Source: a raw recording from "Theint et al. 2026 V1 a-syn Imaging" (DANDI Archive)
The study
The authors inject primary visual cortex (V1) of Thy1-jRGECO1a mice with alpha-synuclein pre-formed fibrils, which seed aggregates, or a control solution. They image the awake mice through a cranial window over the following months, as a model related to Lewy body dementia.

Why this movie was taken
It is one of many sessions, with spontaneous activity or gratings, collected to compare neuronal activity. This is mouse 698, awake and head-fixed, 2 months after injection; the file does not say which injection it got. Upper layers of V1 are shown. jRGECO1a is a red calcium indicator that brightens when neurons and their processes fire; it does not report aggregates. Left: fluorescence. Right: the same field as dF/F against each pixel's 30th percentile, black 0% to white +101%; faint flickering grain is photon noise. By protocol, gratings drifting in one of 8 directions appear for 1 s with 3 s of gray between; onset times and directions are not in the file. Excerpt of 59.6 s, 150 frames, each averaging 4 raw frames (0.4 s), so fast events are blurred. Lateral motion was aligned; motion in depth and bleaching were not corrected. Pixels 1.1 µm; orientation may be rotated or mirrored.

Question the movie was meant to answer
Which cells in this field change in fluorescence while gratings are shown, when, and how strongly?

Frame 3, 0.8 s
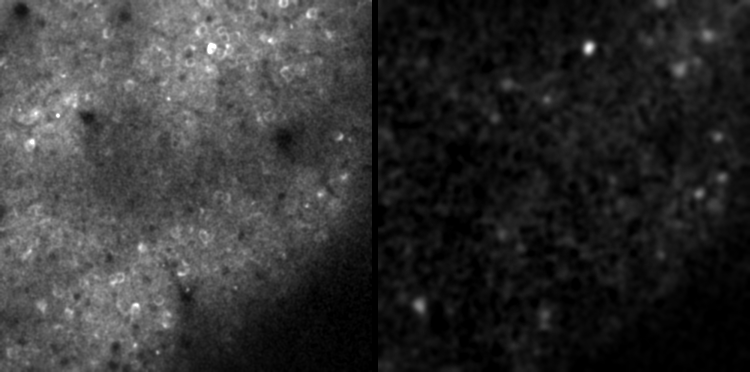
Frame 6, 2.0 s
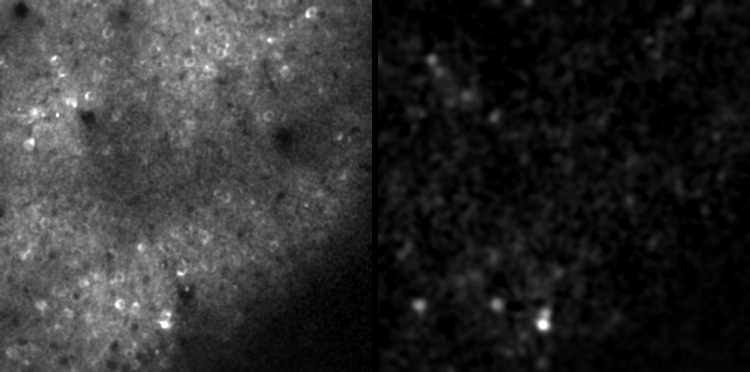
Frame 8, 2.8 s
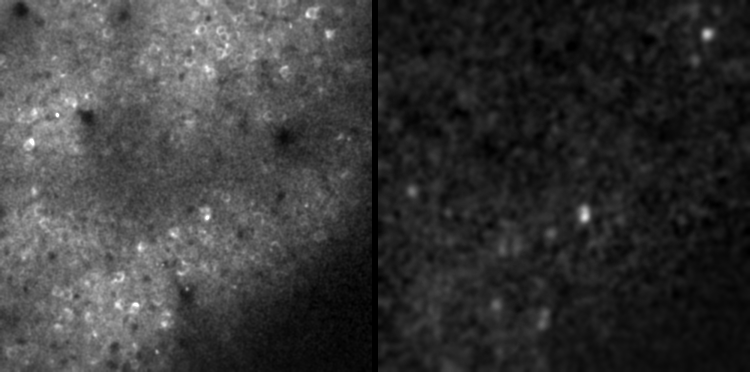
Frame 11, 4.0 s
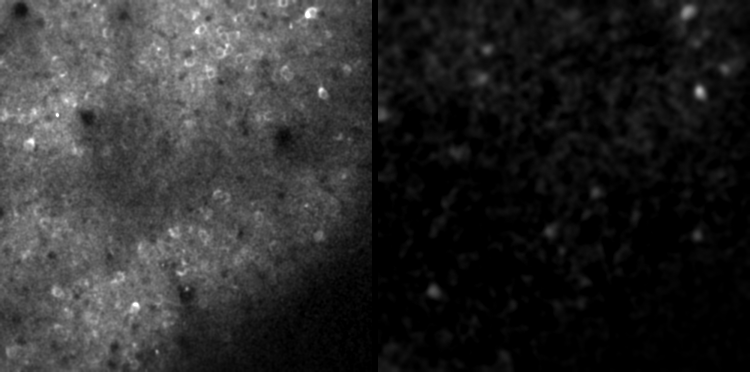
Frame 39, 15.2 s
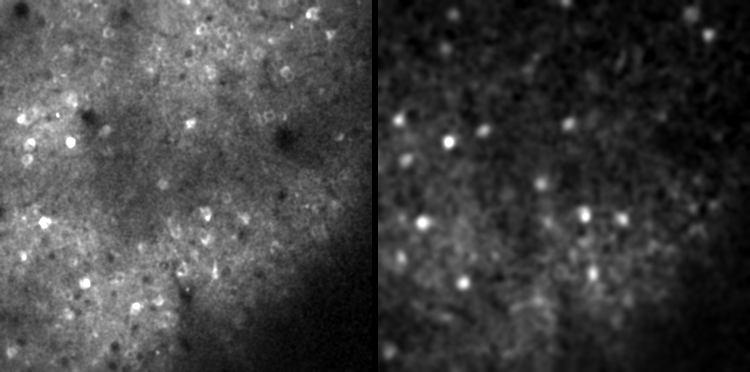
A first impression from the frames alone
Some neurons fire at a preferred time in the gray period, about 0.5-1 s before the next grating, as if anticipating it. The summary lists the tissue-edge cell as firing near 17.6, 21.4, 25.6, 45.6 and 49.6 s (earlier bouts at 0.4-1.6 and 4.4-6.0 s are broader). Folded on the 4.0 s grating cycle, with screen light arriving near phase 2.4-2.8 s, those five fall at phase 1.4-1.6 s, not merely anywhere in the gray. In the contact sheets, one soma near the corner vessel is bright at 34.0, 45.6 and 53.6 s and its neighbour at 10.0, 42.4 and 45.6 s, also mostly phase 1.6-2.4 s. The timing is about 2 s after grating offset, late for an ordinary OFF response given jRGECO1a's fast decay. The fixed 4 s rhythm could be learned, so anticipation is a possible reading. Rebound after suppression, slow OFF firing or a stimulus-entrained arousal cycle are alternatives. The phase alignment comes from the measured times; anticipation is inference from few events.

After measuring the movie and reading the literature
Some visual neurons fire between stimuli, before gratings
In awake mice shown a striped pattern every four seconds, 54 of 334 visual-cortex cells measured in five recordings were most active during the blank gray screen in the last 2 seconds before the next pattern, but nothing here shows that they predict it rather than slowly recover from the last one.

Do some V1 neurons have a preferred moment in the gray between gratings, and does it mean they anticipate the next one? The first is seen. The second cannot be tested here: the interval never varied, and there are no omitted gratings, pupil or running data.

The clip carries its own stimulus clock. Every 4.0 s light leaks onto the detector, in the dark corner and in vessel shadows. That this is the grating is supported by the cells: in three movies (mice 698, 306, 323) their pattern in the light window repeats every eighth presentation (p=0.001 each), as eight directions in a fixed order would give (the fixed order is inferred). In the other two movies the whole population does not show this.

Against that clock, 19 of 117 cells are locked and peak in the late gray, where about 2 would be expected. The four other grating movies give 10/40, 12/72, 9/86 and 4/19, and the spontaneous movie 0/48. In cycles not used for choosing them, the main movie's gray cells are quietest just after the grating, build up over the last two seconds and peak about 0.8 s before onset. Of the reader's four named cells, one is clearly of this kind; one peaks at light onset, one is marginal and one could not be found. Even the good one fires in 6 of 15 cycles. Image motion does not follow the cycle, and neither the display nor the 0.4 s averaging could produce the rhythm, though averaging blurs the timing.

The gray group shows no eight-presentation repeat, while equally small samples of grating cells do. It thus carries no detectable information on the last or the coming direction, unlike the orientation-selective late activity known after brief flashes. Build-up 1.5-2 s after light off is late for an OFF response, given an indicator half-decay under 0.2 s.

The nearest known result is the 'stimulus-inhibited, ramp-up' excitatory neurons of passive mice, which persist with random intervals and were judged to reflect recovery, not prediction; V1 cells ramping before the end of a gray gap were also present before training. I favour such recovery, at about 55%. Two measurements do not help it: gray activity does not scale consistently with the preceding grating response (r from -0.51 to 0.24), and in the main movie it declines slightly before onset (21 of 30, p=0.009). An entrained arousal cycle (about 18%) and learned anticipation (about 12%) remain open.

The source paper could not be opened. What is new is modest: another setting for a known kind of activity.

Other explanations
1. STIMULUS-ENTRAINED AROUSAL, PUPIL OR MOVEMENT, about 18%. For: untuned shared signal; main-movie gray cells covary over cycles (top PC 0.27, shuffle p<0.002), also 698 at 5 months (p=0.026) and 342 (4 cells); gray-period neuropil rises in three movies. Against: covariation not significant in 306 (p=0.26) and 323 (p=0.37); no phase-locked image motion; only a subset of cells. No pupil or running data.
2. LEARNED TEMPORAL ANTICIPATION, about 12%. For: timing, rigid rhythm. Against: build-up starts 1.5-2 s early; no growth over the clip (trend r=-0.31, 0.08, -0.11, -0.15, -0.28), though one minute is too short to judge learning; no direction signal although the order appears fixed; no consistent relation to the following grating response (0.01, 0.19, -0.03, -0.62, 0.27).
3. ORDINARY OFF RESPONSE, about 5%. Against: build-up 1.5-2 s and peak about 2.5 s after light off; half-decay 110-180 ms in Thy1-jRGECO1a lines. Mouse 342, whose gray cells peak earlier, may be closer to this.
4. UNRECORDED DISPLAY EVENT in the gray, or the light marking something other than the grating, about 5%. For: two groups 1.4 s apart resemble ON and OFF cells; the light lasts less than 1 s; gray-period neuropil rises steeply in 698 at 5 months. Against: corner light outside the pulse is flat to about 0.4 of 10 units and the direction repeat sits in the light window.
5. LONG-DELAYED ORIENTATION-SELECTIVE REACTIVATION (PMC4537103), about 3%. Against: it was selective and not evident for flashes over 200 ms.
6. NOISE, MOTION OR PROCESSING, about 2% for the group.

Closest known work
NEAREST: PMC13496207 (Huang et al., Sci Adv 2026; opened in part). Same: passive head-fixed mice, gray intervals, L2/3 excitatory neurons (17-43% stimulus-inhibited in VIS, depending on paradigm) ramping up before the next stimulus; random, jittered and block designs argue against prediction. Differs: medial visual area PM and parietal cortex, 0.2 s static grating plus tone, main intervals up to 2.5 s, GCaMP8f.
PMC10849505 (bioRxiv 2024; opened in part). Same: mouse V1 L2/3 cells ramping to the end of an 800 ms gray gap, present at baseline, unchanged by training. Differs: shorter gap, grating sequences.
PMC4537103 (Funayama 2015; opened in part). Same: delayed V1 activity after a grating. Differs: brief flashes, orientation-selective, starts hundreds of ms after the flash.
PMC6181368 (Thy1-jRGECO1a mice; opened in part): kinetics and mainly glutamatergic expression.
WHAT IS LEFT AS NEW: only the setting (a 3 s gray gap, V1, jRGECO1a, mice of a synuclein study), a peak before onset in one movie, and the lack of a direction signal while grating cells repeat every 8 trials.

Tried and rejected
(a) Light as grating offset or a non-grating event, making the gray group the ON cells: suggested by the 1.4 s gap and weakly by a cycle-similarity (Mantel) test (main r=0.18, p=0.08; all cells 0.23, p=0.02). Set aside because short-gap values are similar at most phases and the 8-cycle repeat is in the light window.
(b) Stray-light clock in other movies: not detected.
(c) The reader's whole-trace circular shift keeps phase locking, so each cycle was rotated independently.
(d) Rebound scaling with the preceding grating response: no consistent relation.
(e) Gray group vs following response: no consistent relation.
(f) Spatial segregation: p=0.009 in the main movie, wide overlap, not tested elsewhere.
(g) All-cell 8-cycle repeat is absent in 698 at 5 months and 342, so the lag-8 contrast is strong in three movies only.
(h) A check stopped before its pooled table; only per-movie rows used. A check's first script failed part-way and was rerun in a check. The pre-onset decline in a check was invalid in three movies.
Could processing create it? Pixel-wise dF/F and contrast were avoided by using the left panel, converted to linear units. Averaging to 0.4 s blurs timing by about one bin but cannot create a 4 s rhythm. Rigid alignment leaves no phase effect. Motion in depth was checked only through image correlation. The 59.6 s excerpt gives only 15 cycles.

